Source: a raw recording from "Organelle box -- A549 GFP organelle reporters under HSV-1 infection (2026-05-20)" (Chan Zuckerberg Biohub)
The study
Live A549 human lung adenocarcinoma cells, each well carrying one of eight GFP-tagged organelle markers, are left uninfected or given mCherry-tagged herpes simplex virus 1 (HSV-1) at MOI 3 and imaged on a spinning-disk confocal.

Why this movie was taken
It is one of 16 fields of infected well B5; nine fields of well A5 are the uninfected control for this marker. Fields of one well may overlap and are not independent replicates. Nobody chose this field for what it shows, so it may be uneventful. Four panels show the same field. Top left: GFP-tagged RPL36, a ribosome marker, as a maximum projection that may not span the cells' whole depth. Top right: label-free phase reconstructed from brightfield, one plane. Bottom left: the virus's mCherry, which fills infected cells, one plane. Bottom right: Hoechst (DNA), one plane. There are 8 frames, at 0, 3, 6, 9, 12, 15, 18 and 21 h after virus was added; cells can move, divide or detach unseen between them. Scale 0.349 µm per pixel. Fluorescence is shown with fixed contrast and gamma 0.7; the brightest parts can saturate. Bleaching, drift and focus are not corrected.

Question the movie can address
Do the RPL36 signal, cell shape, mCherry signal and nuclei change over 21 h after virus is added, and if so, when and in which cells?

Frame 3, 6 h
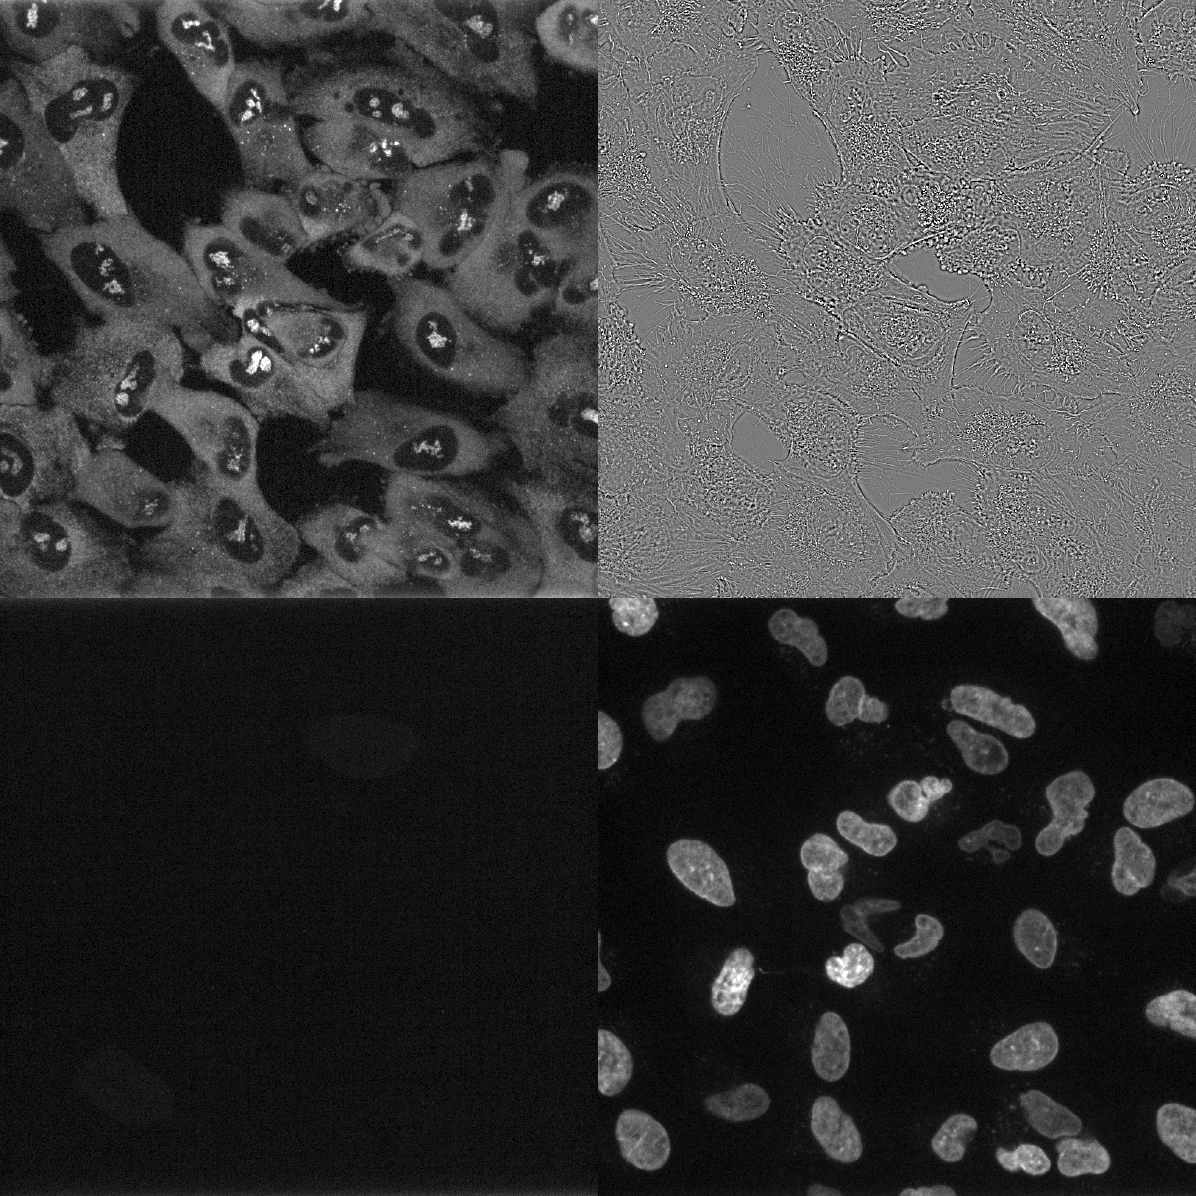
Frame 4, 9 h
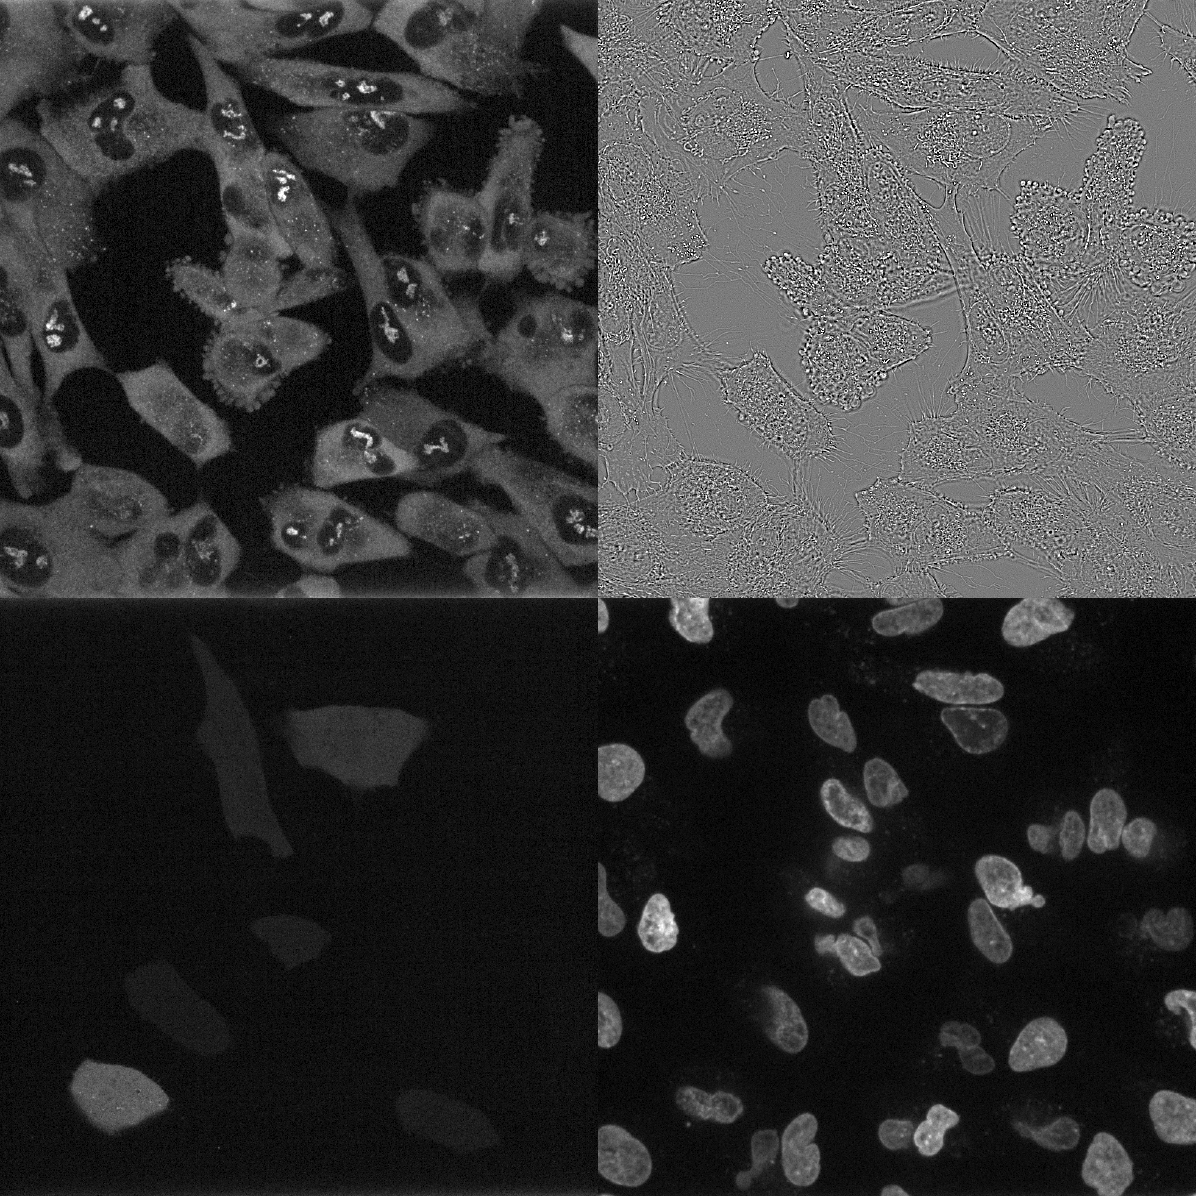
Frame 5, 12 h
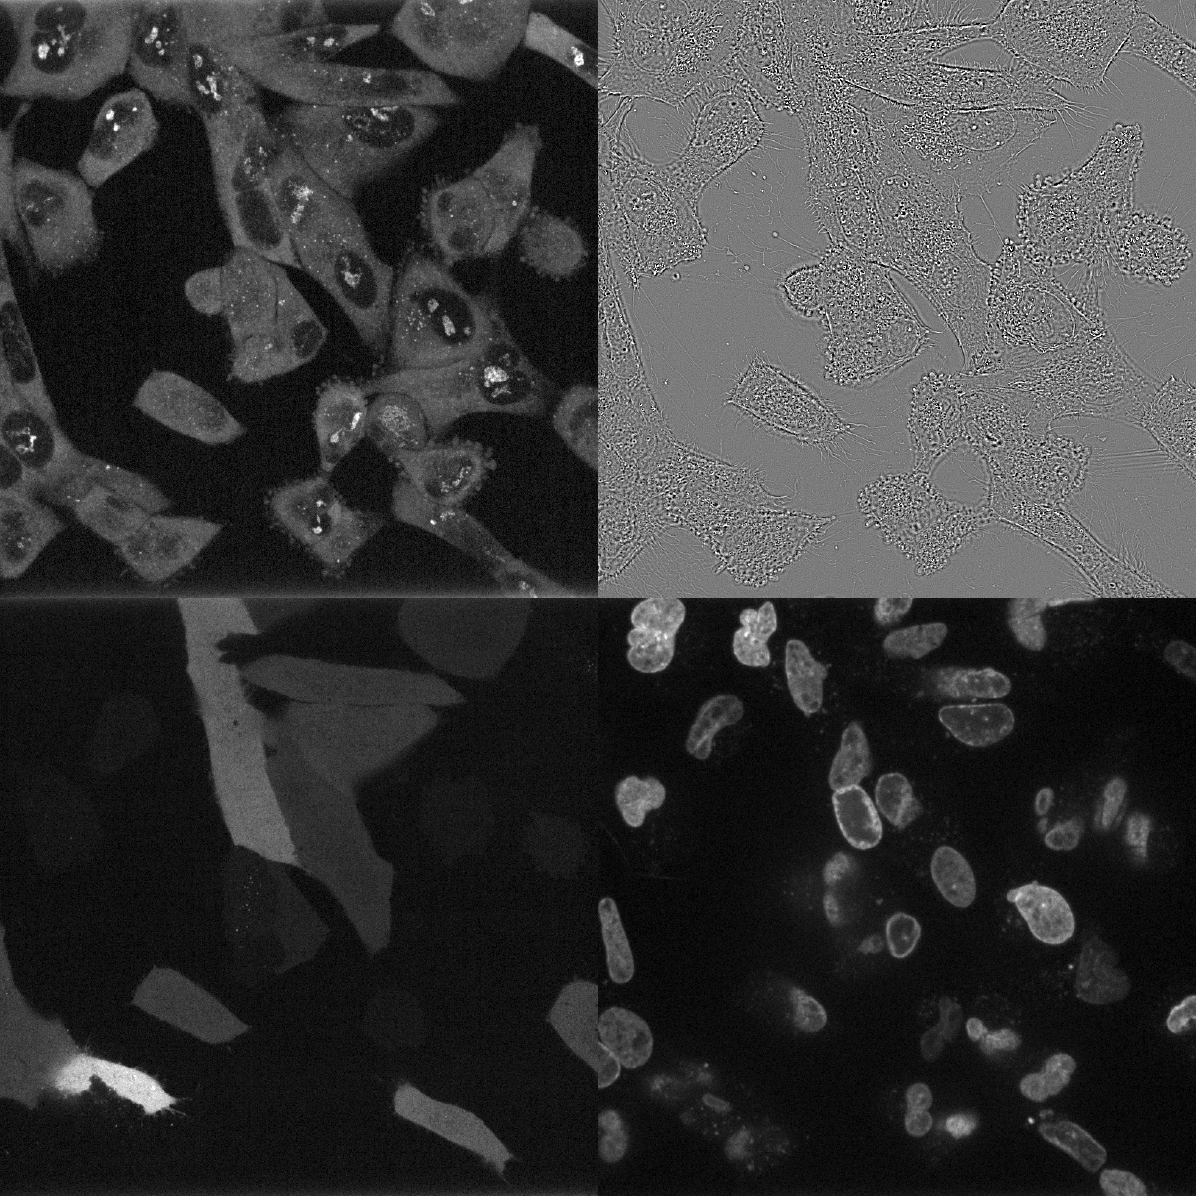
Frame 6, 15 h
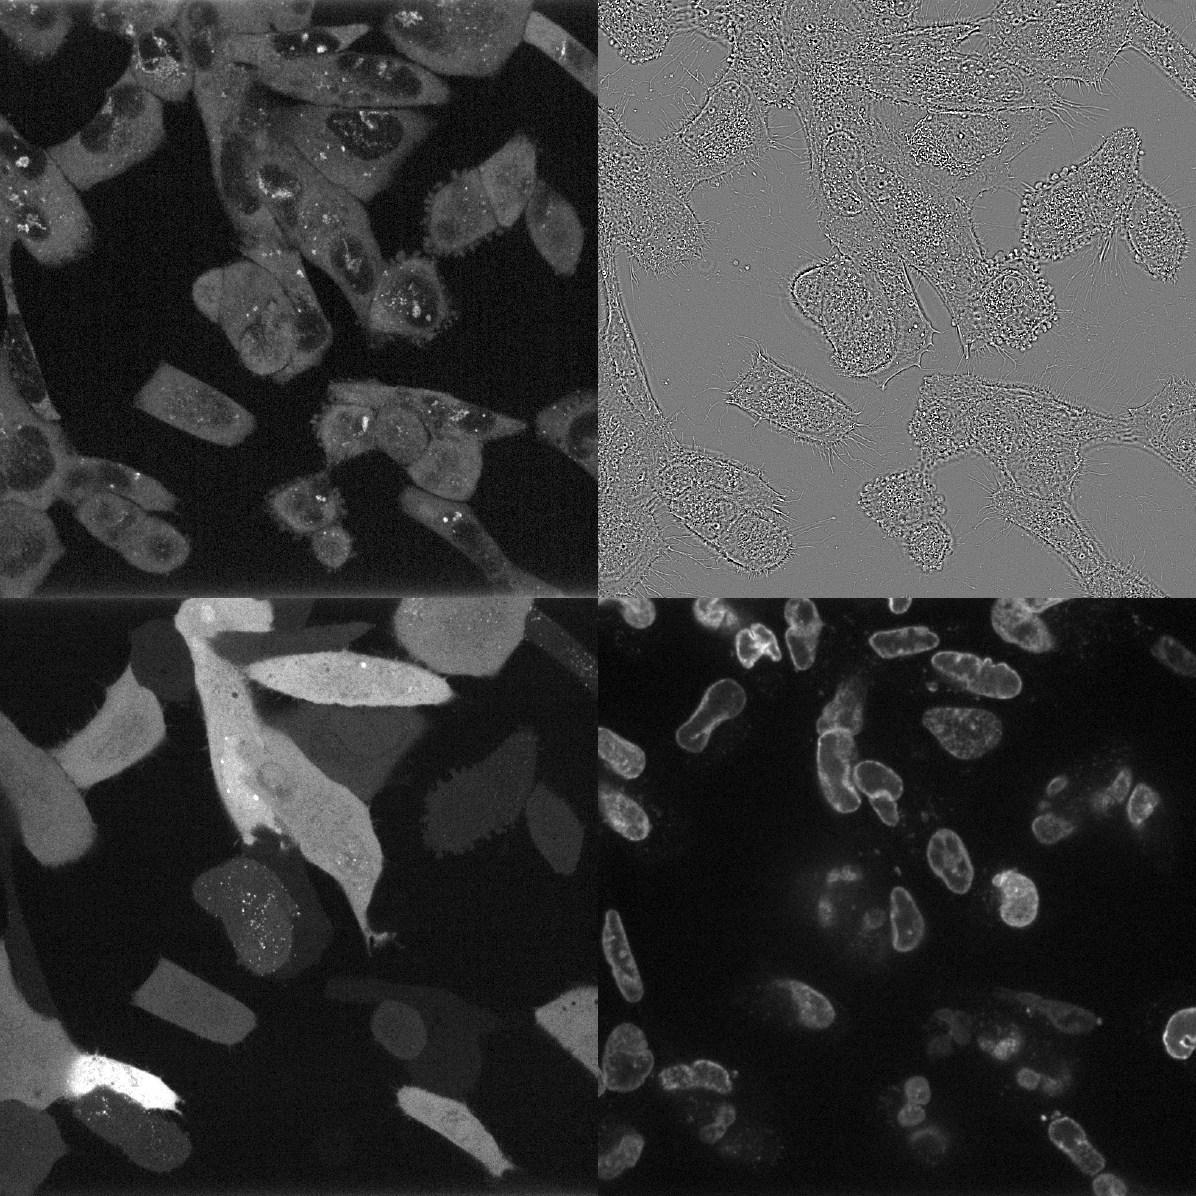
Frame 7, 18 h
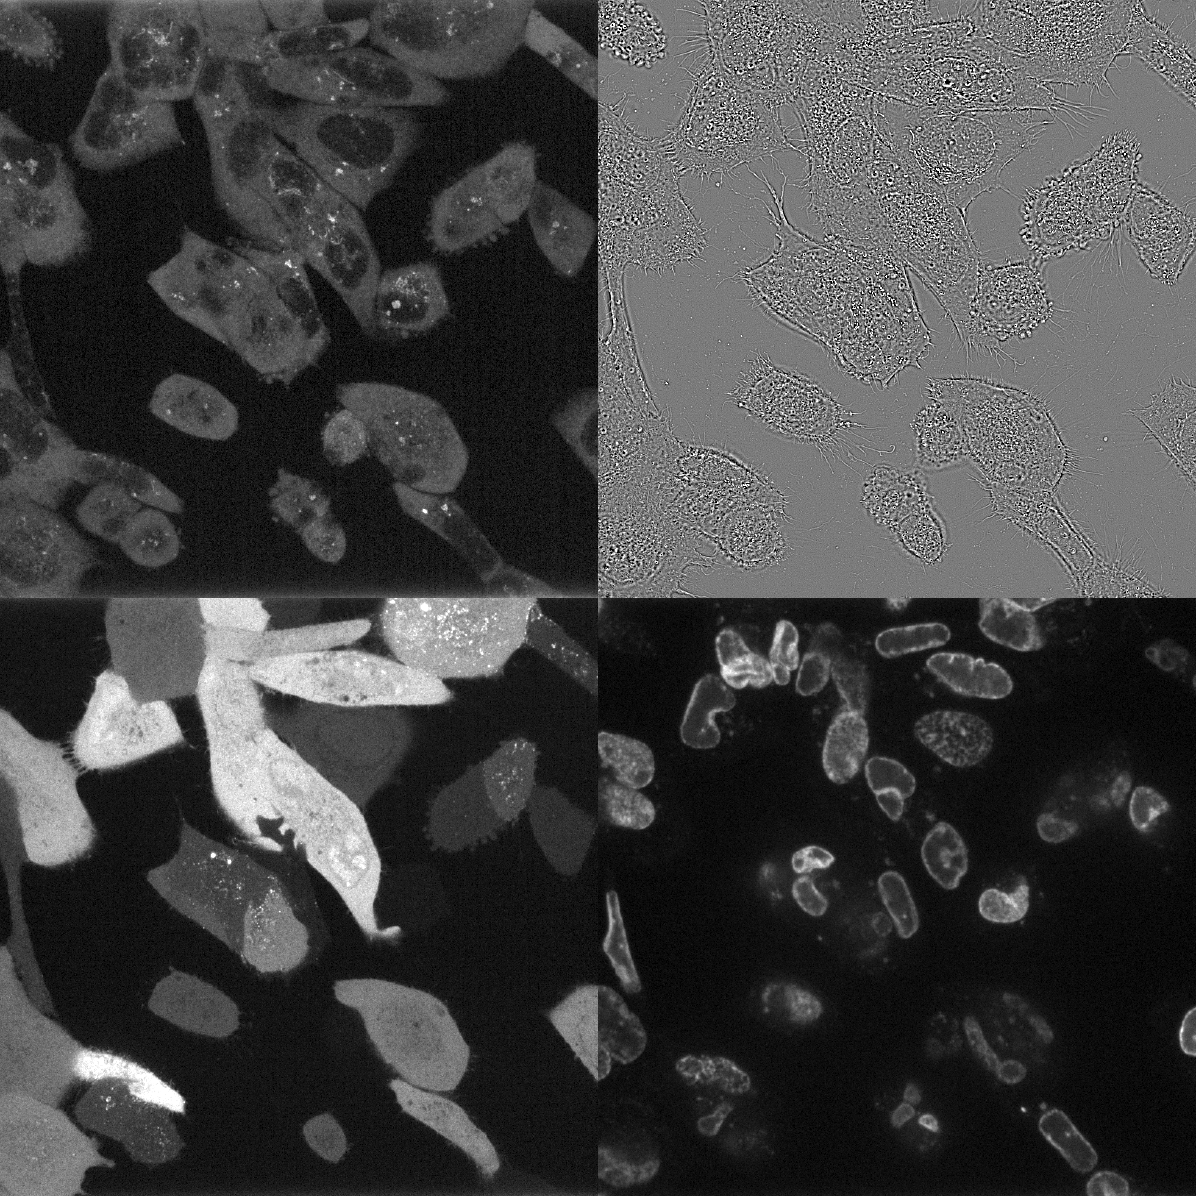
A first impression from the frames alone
Cells that contracted and blebbed early tend to remain low producers, while cells that stayed spread or elongated become the brightest. The frames show the two clusters with heavily beaded margins at 9-12 h. Most of their cells are still dim in mCherry at 21 h. The long, spindle and left-hand cells kept smoother outlines and brightened steeply from 12 to 21 h. Contraction should concentrate a soluble reporter rather than dilute it, so low mCherry is not simply explained by cell volume, although single-plane focus could contribute. Inference: early contraction may mark cells whose infection is restrained, for example by an innate or stress response, or high output may need adhesion and tension. The notes describe blebbing as transient and early but do not link it to later output.

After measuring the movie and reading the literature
Blebbing infected cells show little virus reporter
In four overlapping-prone fields of one herpes-exposed well, 15 of 18 cells whose edges bubbled at 9-12 hours had a dim virus marker at 21 hours, against 18 of 48 smooth-edged cells, but late switch-on of the marker and cell fusion account for much of the difference.

The tests that would decide cause (ROCK inhibition, innate or death reporters, z-integrated mCherry, blind scoring) could not be run, and one that could, matching cells by onset, came out against the claim outside this field.

After virus is added, the A549 sheet retracts and many cells develop beaded margins by 6-12 h. I saw no such cells in two uninfected fields, which are mCherry-negative.

The association itself is there. In this field 6 of 7 cells blebbed at 9-12 h finished below 160 units, against 5 of 14 others; medians 88 and 395. Over four fields of the same well it was 15 of 18 against 18 of 48. Two of three other fields lean the same way, neither decisively; the third cannot be tested. Exceptions run both ways: three blebbed cells exceed 300, smooth 'rect' and 'sprd' stay dim, and L2, quoted as smooth, was mildly beaded and became bright.

Two ordinary differences account for much of it. Blebbed cells turn on later: 5 of 18 positive by 12 h against 28 of 48, and 4 of 18 never against 1 of 48. Among cells positive by 15 h, other fields show no difference (415 and 489, n=4 and 26); in this field a gap remains (88 and 408), but its five blebbed cells are two clusters. Second, the brightest bodies often hold several nuclei: medians 504 for multinucleate and 120 for mononucleate cells. Among mononucleate cells a smaller gap remains, 52 and 136; for transient blebbers alone it is 116 and 157, p=0.10.

Persistence separated best: 12 of 13 cells beaded at 15-21 h ended at 80 or below, against 7 of 57 others. I noticed this after the fact, and it is tied to onset, since only 2 of the 13 were positive by 15 h.

I infer, without a test, that blebbing is a response to exposure that advancing infection usually ends. The nearest result I opened shows HSV-1-exposed cells blebbing when protein synthesis is blocked, with productive infection preventing it (PMC6518028). Variable onset and abortive infection are established (PMC6570482, PMC5671993), and one study found a smaller, rounder HeLa group with higher viral expression (PMC10374626). What is left as new is the tracked association in these A549 cells.

Bleb and nucleus calls come from a GFP projection and mCherry from one plane, so overlap or focus could move individual cells; the right cluster is in focus. The automated bead score did not validate independently. The observation is partly confirmed; restraint by contraction or innate response cannot be told.

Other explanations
1. Fusion or multinucleation makes the bright cells bright. Multinucleate by eye: 23 of 48 non-blebbed v 2 of 18 blebbed; medians 504 v 120 (p=1e-5). In mononucleate cells 52 v 136 remains (n=16 v 25, p=0.004; main 82 v 140, n=6 v 9, p=0.036), so the comparison cells are no longer very bright. Nuclei were coded by eye after mCherry was seen, and some may be binucleate or overlapping cells. Contributes: 0.7.

2. Onset time alone. Outside main, matched cells do not differ (415 v 489, n=4 v 26; stratified p=0.29). Over all fields an onset-stratified difference remains (p=0.005), driven by main. All of it: 0.4.

3. Contraction, lost adhesion or an innate response restrains infection (first reader's idea). Tests needed: ROCK inhibition, IRF3/NF-kB reporter; neither can be run here. 3 of 18 blebbers exceed 300 and 18 of 48 smooth cells stay below 160, so blebbing is neither necessary nor sufficient. 0.1.

4. Focus or thickness: single-plane mCherry v projected GFP. Right-cluster blebs are sharp in mCherry at 15 h. Elsewhere not excluded without the z-stack. Main cause 0.1; some contribution 0.4.

5. Dying cells with blocked expression. No death marker. Several persist 9-12 h without fragmenting. 0.3, overlapping the best explanation.

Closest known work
Nearest, PMC6518028 (passages opened): HSV-1 with protein synthesis blocked gives chromatin condensation and blebbing in 52-62% of cells; ICP0/alpha0 transcript suffices; productive infection blocks it. Same: blebbing goes with infection that cannot progress. Differs: drug block, HEp-2/Vero, no tracking of single cells against a reporter. Left as new: only the tracked association with reporter level in untreated A549 cells, confounded by onset and fusion.

PMC6570482 (passages opened): variable onset and rate, antiviral programme in rare abortively infected fibroblasts. My keyword search there returned no blebbing or shape result.

PMC10374626 (passages opened): simple morphology explains much less viral expression variance than full cellular state; one smaller, rounder HeLa subpopulation had higher viral expression, opposite in direction; fixed cells to 12 h.

PMC5671993 (passages opened): mCherry HSV-1, onset varies by more than 3 h; no blebbing passage returned.

PMC6249643 (passages opened): HSV-1 CPE from 8-10 h, surface roughening at 16 h; in vaccinia more blebbing with AraC.

PMC10317221 (passages opened): cell rounding uncoupled from virus production by a VP22 mutant; population level.

PMC5425256 (not opened; abstract): vaccinia contraction via RhoC-ROCK. PMC5962101 (not opened; abstract): HSV-1 syncytia and PTP1B.

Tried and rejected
Automated bead score as proof: rejected (higher in uninfected fields). Focus as full explanation: rejected only for the right cluster. Saturation: at most 5.6% of mCherry pixels in any frame; it compresses the bright group and would understate the gap. Bleaching: cells in one frame differ in trend, so it cannot make the contrast. Onset-matched effect outside main: looked for, not found. GFP projection could merge overlapping margins or blur nuclei, affecting bleb, tracking and nucleus calls; hand placement excluded cells that could not be followed (including a beaded cell at (460,475) whose place is later taken by a bright fused cell, and several in B5_7), which may favour the claim. Not run: blind second scorer, z-integrated mCherry (z-stack not supplied), remaining fields, perturbations.

